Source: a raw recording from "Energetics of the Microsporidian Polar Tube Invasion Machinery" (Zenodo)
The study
The authors film live spores of the microsporidian Anncaliia algerae in a polar tube firing (germination) assay, in media containing 0, 0.5, 1, 2, 3 or 4% methylcellulose, a thickener that raises viscosity; 0% is the control.

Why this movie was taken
It is one of many recordings collected to compare polar tube firing across viscosities. This is spore 5 of the 4% condition. There is one greyscale panel of high-speed transmitted light (exact contrast method uncertain) and no fluorescent marker: brightness reflects refraction and focus. The field is 14.8 µm wide by 50.0 µm high, 0.0762 µm per pixel after 2x enlargement. There are 366 frames, 7.59 ms apart (about 132 per second), from 0 to 2.77 s. Time 0 is only the clip start; the germination trigger, its timing and the temperature are unknown. The authors cropped the clip in space and time around one spore, probably from a longer acquisition that also supplied other clips; other spores and tubes may be in view, and the record does not mark which spore is the target. All frames were kept, with light smoothing and a fixed contrast curve that boosts faint detail. Anything out of focus or outside the crop may be missed.

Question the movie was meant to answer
In this thickened medium, does a polar tube emerge from a spore, and if so when, along what path, how far and how fast?

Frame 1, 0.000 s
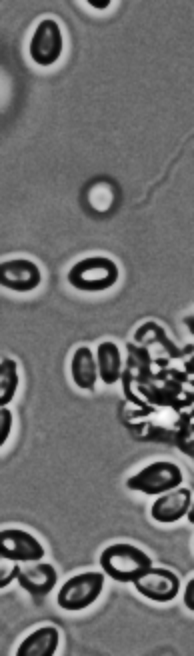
These are dormant-type spores of *Anncaliia algerae*, a microsporidian parasite that infects by injection. Each is an egg-shaped cell about 4 µm long, enclosed by a rigid, chitin-containing wall. From other work, the spore holds a polar tube coiled around its contents and anchored at the thinner-walled apex, along with a membrane stack (the polaroplast), a posterior vacuole and the infectious sporoplasm. On germination, internal pressure, thought to be osmotic, is released as the tube everts through the apex. The tube grows at its tip to many times the spore's length, usually within a couple of seconds, and then carries the sporoplasm through its roughly 100 nm bore. Methylcellulose at 4% should increase drag on the moving tube, testing how much resistance the firing machinery can overcome.

No spore shows a tube clearly leaving its apex yet. The bright-centred spore in the lower group is intact, with a dark refractile border and a tapered end against its neighbour. That neighbour looks paler inside, which could mean partial emptying or just a different focus or orientation. The thin wavy filament that ends about 1 µm from the round, defocused body in the other half of the field is probably a tube discharged earlier, its spore out of view, so some spores here may already have germinated.

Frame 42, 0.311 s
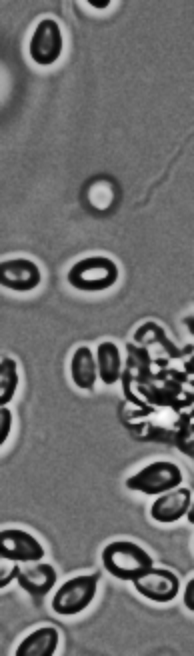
Two spores are firing in this interval. The first lies outside the crop: its polar tube entered between the two spores farthest from the lower group at about 0.023 s and shot toward the round body, out of focus, at roughly 250 µm/s in projection, leaving faint streaks along its path by 0.1 s. A faint bright patch that grew beside the round body from about 0.29 s may be this tube's defocused end. The wavy filament stayed still, supporting its reading as an older discharged tube.

One spore in the lower group has now begun to germinate too. Its wall and pointed apex stayed unchanged until about 0.28 s, when the spore began to recoil, and by 0.304 to 0.311 s a short projection, under about 1 µm, stood at the apex. This is probably the first everted stretch of polar tube, pushed through the thin apical wall by internal pressure. The spore shifted back by roughly 0.5 µm, while the bright-centred spore facing its apex moved about 0.1 µm the other way, so the emerging tube is probably pressing on the neighbour and the viscous medium. The firing spore keeps its shape and mostly dark interior, so nothing yet shows the sporoplasm leaving.

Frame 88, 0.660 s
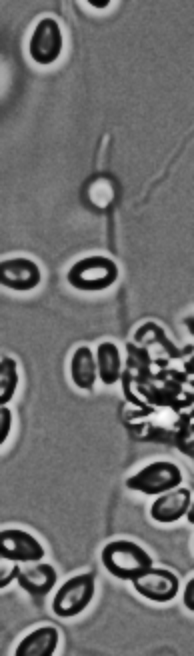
The germinating spore is now firing its polar tube, which has run about 33–35 µm from the apex, some eight to nine spore lengths. This supports the earlier reading of the short projection as the everting tube, although the neighbouring spore's edge hides the join between them. The spore's recoil peaked near 0.9 µm by 0.342 s. The tip cleared the neighbour at about 0.387 s and at first advanced at only about 50 µm/s, then sped up to over 100 µm/s on reaching the clump. It reappeared beyond the clump by 0.562 s at about 200 µm/s, and covered its last 6–7 µm at about 110 µm/s. The slow start may reflect the effort of passing the neighbour, and changes in tilt could alter these projected speeds, but 4% methylcellulose has not stalled the tube.

The laid-down shaft holds its curve while the tip advances, as expected if new tube everts at the tip. The tip's switch from dark to bright contrast past the round body suggests a change in height, making these lengths minimum values.

Inside the firing spore, a clear zone opens at the posterior pole and enlarges throughout the run, while neighbouring spores stay the same. This is probably the posterior vacuole swelling and pushing contents forward, as proposed for microsporidian germination (PMC10381864), although departing coils would also lighten the interior. The wall keeps its size.

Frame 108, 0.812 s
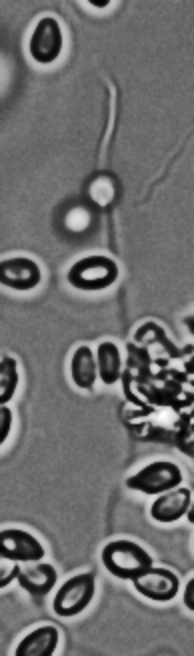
The polar tube is still everting but slowing sharply. Its tip advanced about 4.5–5 µm, bringing the visible path to roughly 38–40 µm. Speed fell from about 75 µm/s at the start to around 20 µm/s by 0.736 s and 10–20 µm/s afterwards. The laid-down shaft behind it barely moved, still consistent with growth at the tip. The slowing probably reflects falling spore pressure, rising resistance along a longer tube and little tube left to evert. The tip also bends and fades, so some of the motion may be out of focus. The clear zone at the firing spore's posterior pole has stopped brightening.

The other tube, from the spore outside the crop, is probably delivering its sporoplasm. Beside the round body, where the faint patch had been, a second rounded body appeared at about 0.755 s and swelled in place to a bright core about 2 µm wide. As it grew, that tube's streak lost about a third of its contrast between 0.789 and 0.812 s, as expected if dense cargo had left the bore. The delivery comes about 0.73 s after the tube entered the field. A body rising into focus would not explain the tube's simultaneous fading. The resemblance means the older round body could also be a released sporoplasm.

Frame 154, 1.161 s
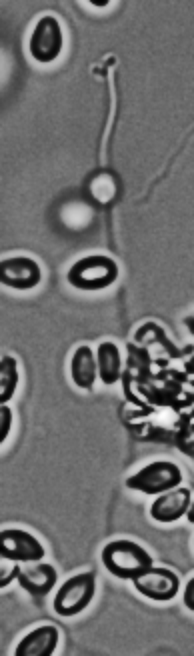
The polar tube has almost stopped reaching forward, and its distal end now appears to be folding up on itself. A dark spot appeared at the tip by 0.873 s, little more than 1 µm ahead of the last visible end. By 0.987 s it had become a hooked chain of several spots, which then clustered beside the shaft. The straight part below still lengthened by about 1.5 µm, at only some 5 µm/s. The last stretch of tube is probably curling as eversion weakens, the spots being bends crossing the focal plane. A hooked end is usual for *A. algerae* tubes in other work (PMC10468886), so the curling need not come from the thick medium. Small droplets leaving the tube cannot be excluded. No rounded sporoplasm has formed at this tip. In the firing spore, the clearing is extending from the posterior pole into the middle, so contents are probably still moving forward.

The second rounded body widened from roughly 1.9 to 2.4 µm, mostly before 0.987 s, while its own tube stayed faded. That fits a sporoplasm that has finished emerging and rounded up, although its softening, dimming edge suggests it is also leaving focus. Its pear-shaped neighbour kept its form, so whether that one is spore or sporoplasm remains open.

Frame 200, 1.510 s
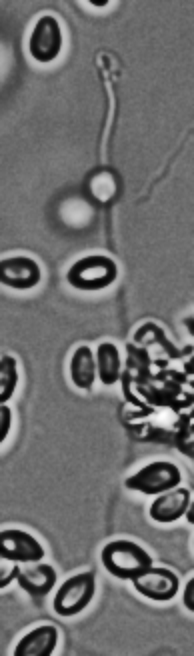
The polar tube has stopped gaining much reach, but its distal end is still rearranging. Between 1.161 and 1.275 s the dark bends on one side of the tip swung in against the shaft. By 1.336 to 1.396 s they formed a narrow loop spanning it, and by 1.510 s further bends had appeared on the opposite side. The tangle lengthened from roughly 1.7 to 2.6 µm, yet its far end advanced only about 0.5 µm. Part of the increase came from loops now lying across the top of the previously smooth shaft.

The linked, continuous loops favour folding tube over separate droplets. Residual eversion probably keeps feeding slack into a tip held by the thick medium, although relaxation of tube already out could contribute. Below the tangle the shaft holds its curve, so it is not sliding forward as a whole.

No rounded sporoplasm has emerged at this tip, and the firing spore keeps its shape. The second rounded body broadens only slightly while it dims, which fits slow defocus better than further delivery.

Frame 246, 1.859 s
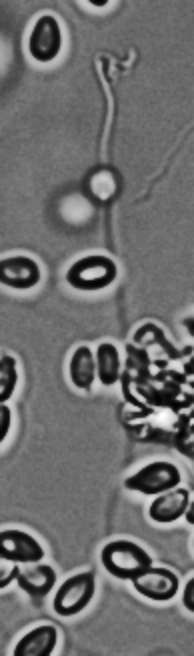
The polar tube's end is now opening out sideways without gaining forward reach. Its bunched bends first spread to one side of the shaft by 1.571 to 1.624 s. They then drew out into a hooked arm, whose end turned forward by 1.799 to 1.859 s. The arm's end moved about 2 µm, only a few µm/s, while the tangle's front stayed level or fell back slightly. Weak residual eversion probably pushes the tip along whichever path resists least, though elastic uncoiling of slack tube, or its rotation into focus, would look similar.

The opened arm looks like continuous thread, further favouring folded tube over droplets. As the loops move aside, the shaft is seen to run smoothly for roughly 1.5 µm farther. Below it the shaft is fixed. No rounded sporoplasm has appeared at this tip. The middle of the firing spore continues to lighten slowly, so contents may still be leaving it. Both rounded bodies keep their form, drifting only slightly with the medium.

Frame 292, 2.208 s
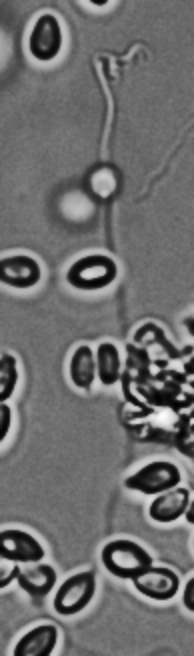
The polar tube is still creeping out at its far end, again sideways rather than forward. The hooked arm changed little until about 1.973 s. It then lengthened away from the shaft, and by 2.148 to 2.208 s its end had arched over and begun to turn back. The arm's end moved only about 1.5–2 µm, roughly 5 µm/s on average, far below the firing speed of over 100 µm/s.

The smooth, thread-like arm continues to favour folded tube over droplets. The bunched bends at its base remain while the arm grows, so simple uncoiling of that slack does not obviously account for all the new length. Weak residual eversion, driven by the last of the spore's pressure, is therefore probable, though tube rotating into focus could add apparent length.

The shaft below keeps its curve, the firing spore keeps its shape, and no rounded sporoplasm has appeared at this tip. The second rounded body, probably another spore's sporoplasm, keeps its size; the identity of the older one remains open.

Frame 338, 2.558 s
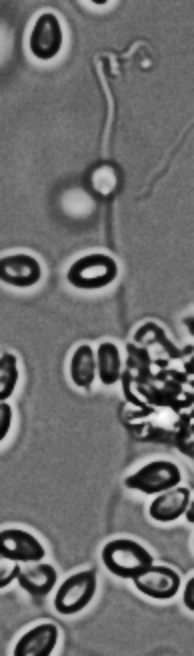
The polar tube may now be starting to deliver its cargo. Its hooked arm changed little until about 2.497 s, its end only curving slightly farther back. A faint bright dot came up at the turned-down end by about 2.53 s, and by 2.558 s it was compact and roughly 0.7 µm across. This is the first rounded structure seen at this tip, about 2.25 s after firing began. It is probably the first sporoplasm to emerge, since in other work the sporoplasm leaves the open tip and becomes spherical (PMC10931468). If so, eversion is complete and the earlier sideways creep was its last stretch.

The dot is far smaller than a whole sporoplasm, so it could instead be a fluid droplet, or the tube's end bending through focus and seen end-on. Continued growth would favour sporoplasm.

The shaft and bunched bends hold their shape. The firing spore keeps its outline, but its interior is now clear from the posterior pole through the middle, leaving only the apical third dark, so much of its contents has probably already moved forward or into the tube. Both rounded bodies keep their form.

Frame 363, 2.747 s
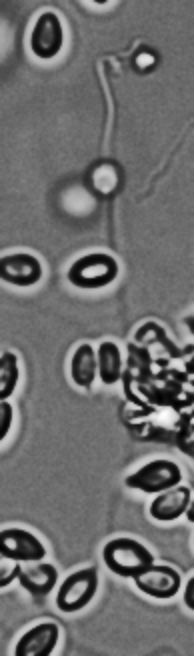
The polar tube is delivering its sporoplasm. The dot at its hooked end stayed small until about 2.656 s, then by 2.687 s became a bright, dark-rimmed droplet. It kept swelling in place, reaching roughly 1.2 µm across the core, or about 2.3 µm with its rim, by 2.747 s. This supports the sporoplasm reading over a bend seen end-on. The infectious cytoplasm has probably been squeezed through the narrow bore and is rounding up at the opening, some 2.4 s after firing began, so 4% methylcellulose did not prevent delivery.

The delay after the fast run suggests that cargo exit follows the slow final eversion. The tube still holds its path, but it is fading first along its spore-side half, beginning near the spore and reaching beyond the clump by 2.74 s, while the stretch near the tip is little changed. Dense contents are probably clearing from the spore end first.

The firing spore moves forward by about 0.3 µm, mostly after 2.71 s, and keeps its walled shape. Its clear interior now begins to extend into the apical third. The droplet resembles the second rounded body, strengthening that body's reading as an earlier sporoplasm. Whether this one has finished emerging remains open.

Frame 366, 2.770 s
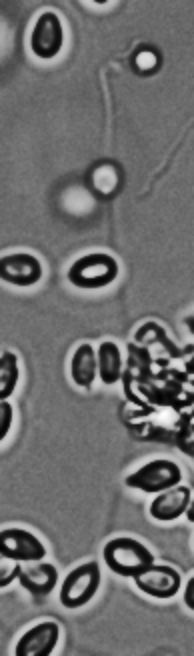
The polar tube is emptying its last cargo into the droplet and appears to be shortening as it does so. The droplet grew in place from roughly 2.3 to 2.7 µm including its rim, and its core widened from about 1.2 to 1.6 µm, turning from uneven to round, as expected of sporoplasm rounding up under its membrane. In the same 23 ms the apical third of the firing spore turned clear, so the whole interior is now bright, consistent with the last contents leaving through the apex.

By 2.770 s the upper shaft and its bends had thinned and faded abruptly, after the spore-side tube had already faded. That spore-to-tip order fits the trailing end of dense cytoplasm leaving the bore, and in another microsporidian empty tubes are thinner than cargo-filled ones (PMC10931468), although a height change could dim it too. The shaft's upper bend dropped back about 0.6 µm, while the firing spore moved about 0.35 µm toward its tube. These opposing movements suggest the tube is contracting or pulling taut, probably as a wall stretched by passing cargo relaxes. Tube shortening once the sporoplasm is released has been reported in other work (PMC10468886).

The firing spore's wall stays egg-shaped, so delivery needs no visible collapse. The clip ends with the sporoplasm still at the tip, leaving its final size and detachment unknown.

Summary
A microsporidian spore is a pressurised injection device: its coiled polar tube everts through the thin apex, then carries the sporoplasm toward a host cell. Here, one *A. algerae* spore in the lower group fired in 4% methylcellulose. It began to recoil at about 0.28 s, and a short projection stood at its apex by 0.304–0.311 s. The tube cleared the neighbouring spore at about 0.387 s and emerged beyond the clump by 0.562 s, while its laid-down shaft held its curve, as expected of eversion at the tip. A clear zone, probably the swelling posterior vacuole, opened at the spore's posterior pole during this run. Advance slowed by 0.736 s and forward reach nearly stopped around 1.0 s. Between about 0.9 and 2.5 s the distal tube folded into bends and crept sideways as a hooked arm, while clearing spread through the middle of the spore. A small dot at the tube's end by about 2.53 s swelled from 2.687 s into a droplet about 2.7 µm wide with its rim at 2.770 s, very probably sporoplasm. The spore's apical end then cleared, and the tube faded from the spore side toward the tip and appeared to shorten. The wall stayed egg-shaped. A second tube, from a spore outside the crop, entered at 0.023 s and very probably delivered its own sporoplasm from about 0.755 s.

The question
The movie answers this clearly for emergence, timing and path, and partly for length and speed. A tube emerges at about 0.30 s, passes a neighbouring spore and the clump, and continues beside the rounded bodies. By 0.812 s its visible path is about 38–40 µm; later folding and sideways creep add several micrometres. Tip speed was about 50 µm/s past the neighbour, about 110 near the clump, about 200 beyond it (0.56–0.61 s), about 110 to 0.660 s, about 20 by 0.736 s and only a few µm/s after 1 s. The 0.812, 1.510, 2.558 and 2.770 s frames show the sequence. Lengths are minimum values because the clump hides part of the tube and height is unmeasured. One spore cannot show methylcellulose's effect: a 0% control clip shows the same order of fast run, hooked tip, pause, delivery, and tube thinning and shortening.

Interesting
1. Cargo timing differed between two spores in the same field. It appeared about 2.25 s after firing here, but about 0.73 s after the second tube entered the crop, against about 1.1 s after emergence in a 0% control clip. The second tube's true firing time is unseen, so its delay is a minimum, but viscosity alone may not set the pause. Measure tube length, local obstruction and delay across many spores.

2. The spore cleared from posterior pole to apex, and in the last 30–40 ms the tube faded from the spore side to the tip, its upper bend dropped back about 0.6 µm, and the spore moved about 0.35 µm toward it. This may be the trailing end of the cargo crossing the tube, with a stretched wall relaxing behind it. I am fairly sure of the order and moderately sure of the retraction; a height change could contribute. Labelled wall and cytoplasm with volumetric imaging would test it.

3. The second rounded body appeared at 0.751–0.759 s, and the second tube lost about a third of its contrast as the body grew, the same pairing seen later at the first tube's tip. Two spores therefore fired within about 0.3 s of each other, assuming the second fired shortly before entering view. I am fairly confident it is sporoplasm; whether firing is clustered needs wide-field timing.

